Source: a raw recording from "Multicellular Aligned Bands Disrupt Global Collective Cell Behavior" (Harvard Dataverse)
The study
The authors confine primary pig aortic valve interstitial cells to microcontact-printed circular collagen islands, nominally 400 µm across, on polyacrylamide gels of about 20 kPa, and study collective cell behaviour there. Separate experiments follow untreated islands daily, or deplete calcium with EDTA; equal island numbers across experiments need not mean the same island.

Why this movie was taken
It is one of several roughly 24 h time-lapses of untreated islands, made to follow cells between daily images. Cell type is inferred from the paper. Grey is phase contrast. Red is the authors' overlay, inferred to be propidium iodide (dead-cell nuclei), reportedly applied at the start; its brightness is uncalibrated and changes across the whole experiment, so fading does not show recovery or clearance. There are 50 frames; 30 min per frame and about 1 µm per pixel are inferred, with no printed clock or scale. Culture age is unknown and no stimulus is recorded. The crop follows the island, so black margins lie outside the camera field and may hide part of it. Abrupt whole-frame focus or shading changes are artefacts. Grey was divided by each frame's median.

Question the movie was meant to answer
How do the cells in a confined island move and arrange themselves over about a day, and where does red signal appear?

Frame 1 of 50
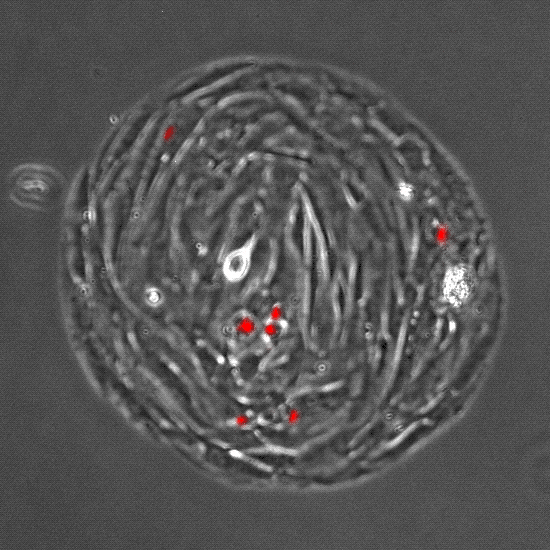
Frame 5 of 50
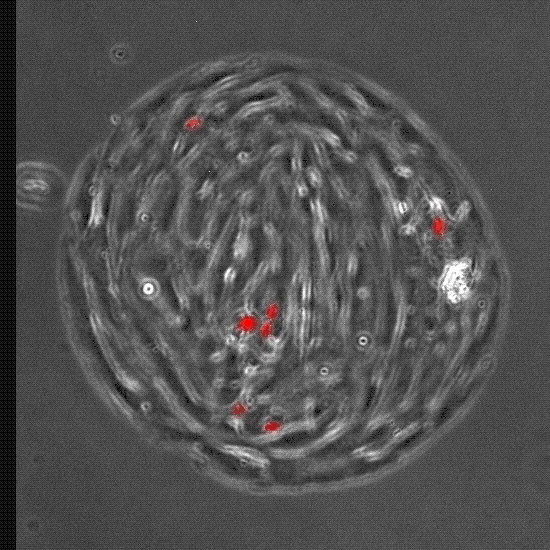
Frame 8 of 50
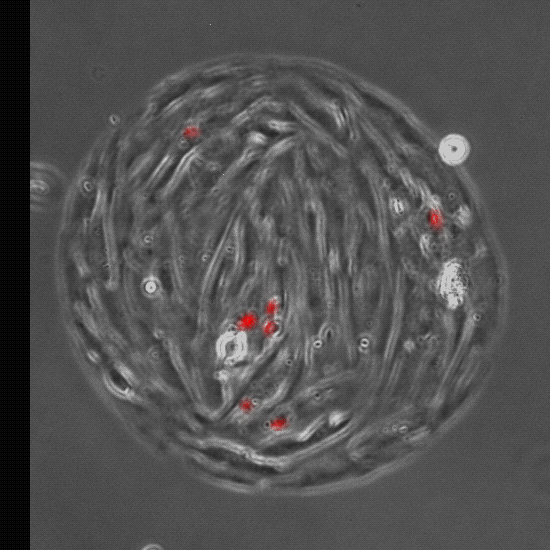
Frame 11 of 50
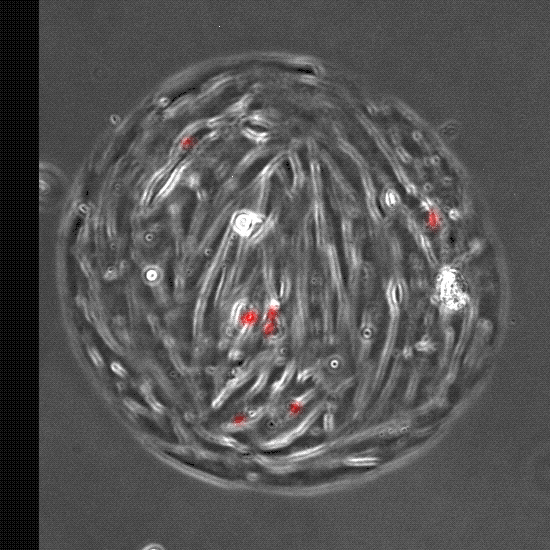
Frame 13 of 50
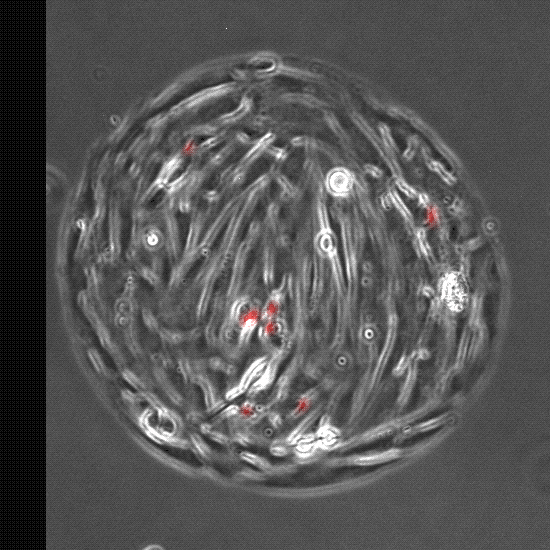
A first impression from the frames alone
Dead nuclei and inert material drift inward from every side, not around the island. The notes tested for rotation and found conflicting senses. Comparing first and last positions relative to the island centre suggests a different pattern. The arch-flank nucleus, the opposite-flank nucleus and the granular clump each end roughly 10-13% of the island diameter nearer the centre, about 40-50 µm if the island is 400 µm. The later rim site moves inward less, and the two convergence-zone nuclei by only a little. The three central nuclei stay and bunch closer together. The island outline hardly changes. Conflicting tangential motion with a common inward component would fit cells being added to or thickening the rim band, living cells crawling outward beneath passive material, or a centre that collects what cannot crawl. Positions were read by eye from contact sheets, and one convergence-zone nucleus has an identity gap while the dye was undetectable.

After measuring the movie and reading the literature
Crowded cell islands creep inward from the rim
On four small round islands of heart-valve cells, the outer part of the visible cell layer crept towards the middle over about a day while the outline stayed the same size, and most dead cells near the edge drifted inward as well; what drives this was not tested.

Not established first: the cause of the motion was not tested, dead sites were not shown to follow local flow individually, and the source paper could not be read.

The first reader said that dead nuclei and a granular clump drift inward from several sides while the outline stays put. Tracking confirms it. Fitted radius is unchanged and a substrate dot holds its distance, yet the arch-flank nucleus goes from 186 to 124 px from the centre, the opposite-flank one from 166 to 120, the clump from 177 to 131 and the late rim site from 186 to 160. Nine of 10 outer segments, from about five objects, move inward; central nuclei do not. 'Not around the island' is too strong, because tangential shifts occur too.

The reader's suggestions differ in what the living layer should do, so I measured the visible layer. With dead and bright bodies masked and matching bias cancelled by time reversal, its outer zone moves inward at 0.61 px per frame here and 0.67, 0.88 and 0.58 in the other islands, in 41 to 48 of 49 frame pairs. The method recovers planted expansion and reads zero for defocus alone. Net outward crawling of the visible layer is therefore contradicted, although about 30% of moving vectors point outward.

Do dead bodies ride this motion? Across the four islands 26 of 30 outer segments move inward, at a mean -0.89 against -0.64 px per frame in a nearby non-overlapping ring. Framewise correlation is positive in 26 of 30, but shared frame jitter can raise it, and outer segments with faster local flow do not significantly drift faster (Spearman 0.19, p=0.31). Carriage is plausible, not shown; a bounded random walk adds to any single path.

Area added at the rim could drive the flow, but it was not counted, and a texture proxy gave no clear interior crowding within frames 26-50. The aligned rim did not thicken in the main movie. Phase contrast shows one plane without labelled live nuclei: layering, a basal counterflow or moving surface features could lie behind what looks like flow. Cropping does not explain it, since outside marks do not move inward.

The nearest opened paper reports inward flow of mesothelial cells at +1/2 defects; another finds none for fibroblasts at +1 defects. What remains is inward layer motion across four valve-cell islands at constant outline. Labelled nuclei, gel-bound beads and division counts by radius would decide.

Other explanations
1. Living cells crawl outward beneath passive material: as net motion of the visible layer, contradicted. But about 30% of moving vectors point outward (1464 of 4796 in the main movie), and a counterflow in a deeper layer is invisible in this single phase plane (15%).
2. Rearward surface transport or ruffles on rim cells, with cell bodies staying put: kymographs show inward-slanting outlines, against, but no nuclei are labelled, so not excluded (15%).
3. Bounded random motion: contributes to individual sites (null mean -5 to +3 px, SD 23-30), cannot make a layer-wide field inward in 41-48 of 49 frame pairs; may still explain the scatter of dead sites (10%).
4. Thickening aligned rim: tangential order inside r=90-150 px falls in the main movie, against; in 12-2 and 7-1 it rises slightly in places, so only the main movie argues against it.
5. Imaging or registration artefact: fixed radius, outside marks, planted controls and time reversal are against (5%). Two marks in a check wandered inward because windows crossed the moving black margin; tracked again in a check.
6. Flow to nematic defects near the rim: inward in all 8 sectors of all four islands, so not the whole cause (5%).
7. Selective collection in the centre: not needed, since surrounding texture moves in as well.

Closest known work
Nearest: PMC8337086 (opened at passages): elongated mesothelial cells show net inward flow at +1/2 defects, with higher density, also on 3 kPa gels. Same: net inward flow of elongated cells on soft gel; differs: local to defects, unconfined, no dead material followed.
PMC10372565 (opened at passages): 3T6 fibroblasts at induced +1 defects move azimuthally with no broad inward flow; density attributed to division. It cites inward migration in other cell types. Contrasts with these islands.
PMC10019763 (opened at passages): myoblast sheets bilayer; confined domains give asters or spirals and complex layers; no rim-to-centre measurement in the passages seen.
PMC8478414 (opened, no match for inward-flow words): confined rat fibroblasts condense; different endpoint.
PMC8963879 (not opened, abstract only): bacterial inward growth.
Left as new: island-wide inward layer motion with constant outline in four valve-cell islands, and inward drift of most outer dead sites.

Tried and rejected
First edge segmentation failed and was replaced. Forward-only flow estimates were 13-21% larger than the time-symmetrised ones and were dropped as the headline. In the central zone of 7-1 forward and reversed estimates had the same sign (-0.20, -0.15), so that forward value was matching bias. The first local-texture comparison used windows overlapping the sites; redone with a separate ring, where the outer correlation became non-significant. Island-wide rotation: mixed in sign between annuli. Fading of flow towards the centre is weak in 12-2 (-0.47 inside 0.4 R). Three dots inside the main island tracked ambiguously, one almost unchanged in radius (203->201 px). Bunching of the central nuclei was not separately measured. Counts of rim division and landing were not made.

